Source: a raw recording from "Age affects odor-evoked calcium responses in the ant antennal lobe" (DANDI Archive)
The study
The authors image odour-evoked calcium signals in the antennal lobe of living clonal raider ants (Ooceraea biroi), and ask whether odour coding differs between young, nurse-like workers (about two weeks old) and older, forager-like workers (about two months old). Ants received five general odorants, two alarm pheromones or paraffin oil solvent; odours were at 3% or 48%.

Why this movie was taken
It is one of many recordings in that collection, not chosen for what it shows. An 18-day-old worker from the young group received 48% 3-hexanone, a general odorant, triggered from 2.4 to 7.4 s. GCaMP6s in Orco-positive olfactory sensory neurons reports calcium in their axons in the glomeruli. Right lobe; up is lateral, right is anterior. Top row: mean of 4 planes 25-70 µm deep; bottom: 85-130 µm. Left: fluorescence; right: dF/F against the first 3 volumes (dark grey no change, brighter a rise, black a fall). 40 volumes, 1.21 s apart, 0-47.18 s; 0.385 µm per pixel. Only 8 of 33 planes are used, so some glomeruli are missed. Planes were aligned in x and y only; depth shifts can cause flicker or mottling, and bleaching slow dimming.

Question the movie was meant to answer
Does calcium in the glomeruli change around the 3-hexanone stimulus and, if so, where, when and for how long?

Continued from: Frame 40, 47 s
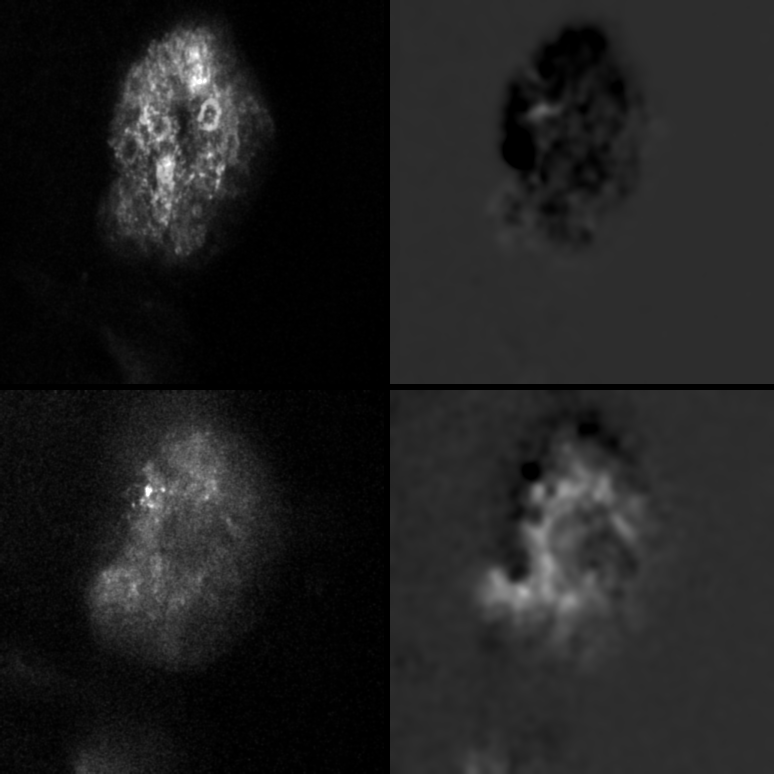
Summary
Olfactory sensory neurons carry odour information from the antenna to glomeruli, where calcium entering their terminals drives transmitter release. GCaMP6s showed these terminals quiet until 4 s, then loading calcium faintly at 5 s and strongly by 6 s, mostly in the deep lobe. Separate patches merged by 10 s into a broad active region with lateral-central, central and posterior-medial strong zones. Calcium peaked at about 11-12 s, after the odour command ended at 7.4 s, then cleared slowly, halving by about 25 s. The decline was close to proportional: the posterior-medial zone and posterior strip that stood out around an anterior hollow by 34-35 s were mainly the most strongly driven inputs. At 36 s a probable depth shift cut the signal at both depths; it rebounded by 38 s. About 15% of the peak rise remained in the strong zones at 47 s. Shallow glomeruli responded less: a posterior-medial group and a posterior-lateral arc rose by 6 s and faded with the deep signal. Lasting shallow falls probably reflect displacement and bleaching rather than inhibition.

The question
Yes: calcium rises after 3-hexanone begins, but the movie answers the question only partly. The 0 s frame shows the flat baseline, 5-6 s the onset, and 10-12 s the broad deep response and its peak, with weaker shallow posterior rises. Frames at 28 and 35 s show slow decay, and 47 s shows that deep calcium has not returned to baseline, so the response lasts at least about 40 s. Scattered light and plane averaging prevent counting glomeruli, and displacement, clearest at 36 s, obscures exact decay rates and any real falls. In another recording the same ant received 48% propionic acid with the same timing and showed no comparable rise, only a slow fall and similar one-volume dips, so the trigger or airflow alone is an unlikely cause. A paraffin oil trial would still be the proper control.

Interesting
1. Calcium persists far beyond the odour command, and the strong zones decay together, suggesting a shared cause such as lingering odour, though prolonged receptor firing or slow extrusion remain possible. Persistence is fairly certain; its cause is not. In Drosophila, some receptor-axon calcium outlasts near-rectangular odour pulses, but most responses reach baseline within 20 s recordings (PMC5960692). Measuring odour at the antenna with a photoionisation detector while recording sensilla would separate delivery from firing; briefly stimulating the axons directly would test extrusion.

2. The same odour at the same strength can drive this ant's lobe very differently: in its other 48% 3-hexanone recording the relative deep rise was about three times larger, halved only at about 30 s, and strongly involved shallow glomeruli. The difference is clear, its cause is not: delivered dose, sensitisation, resting brightness or imaging depth could each contribute. Repeats with measured odour delivery and depth-corrected volumes would separate these.

3. The structure medial to the lobe rises and fades alongside the deep terminals, slightly more slowly at first, and hardly changes during the 36 s disturbance. If it is the opposite lobe, both sides may be recruited together. The rise is clear, and absent with propionic acid; the identity is only probable. A wider field covering both lobes would settle the identity, and stimulating or removing one antenna would show whether each side depends on its own input.

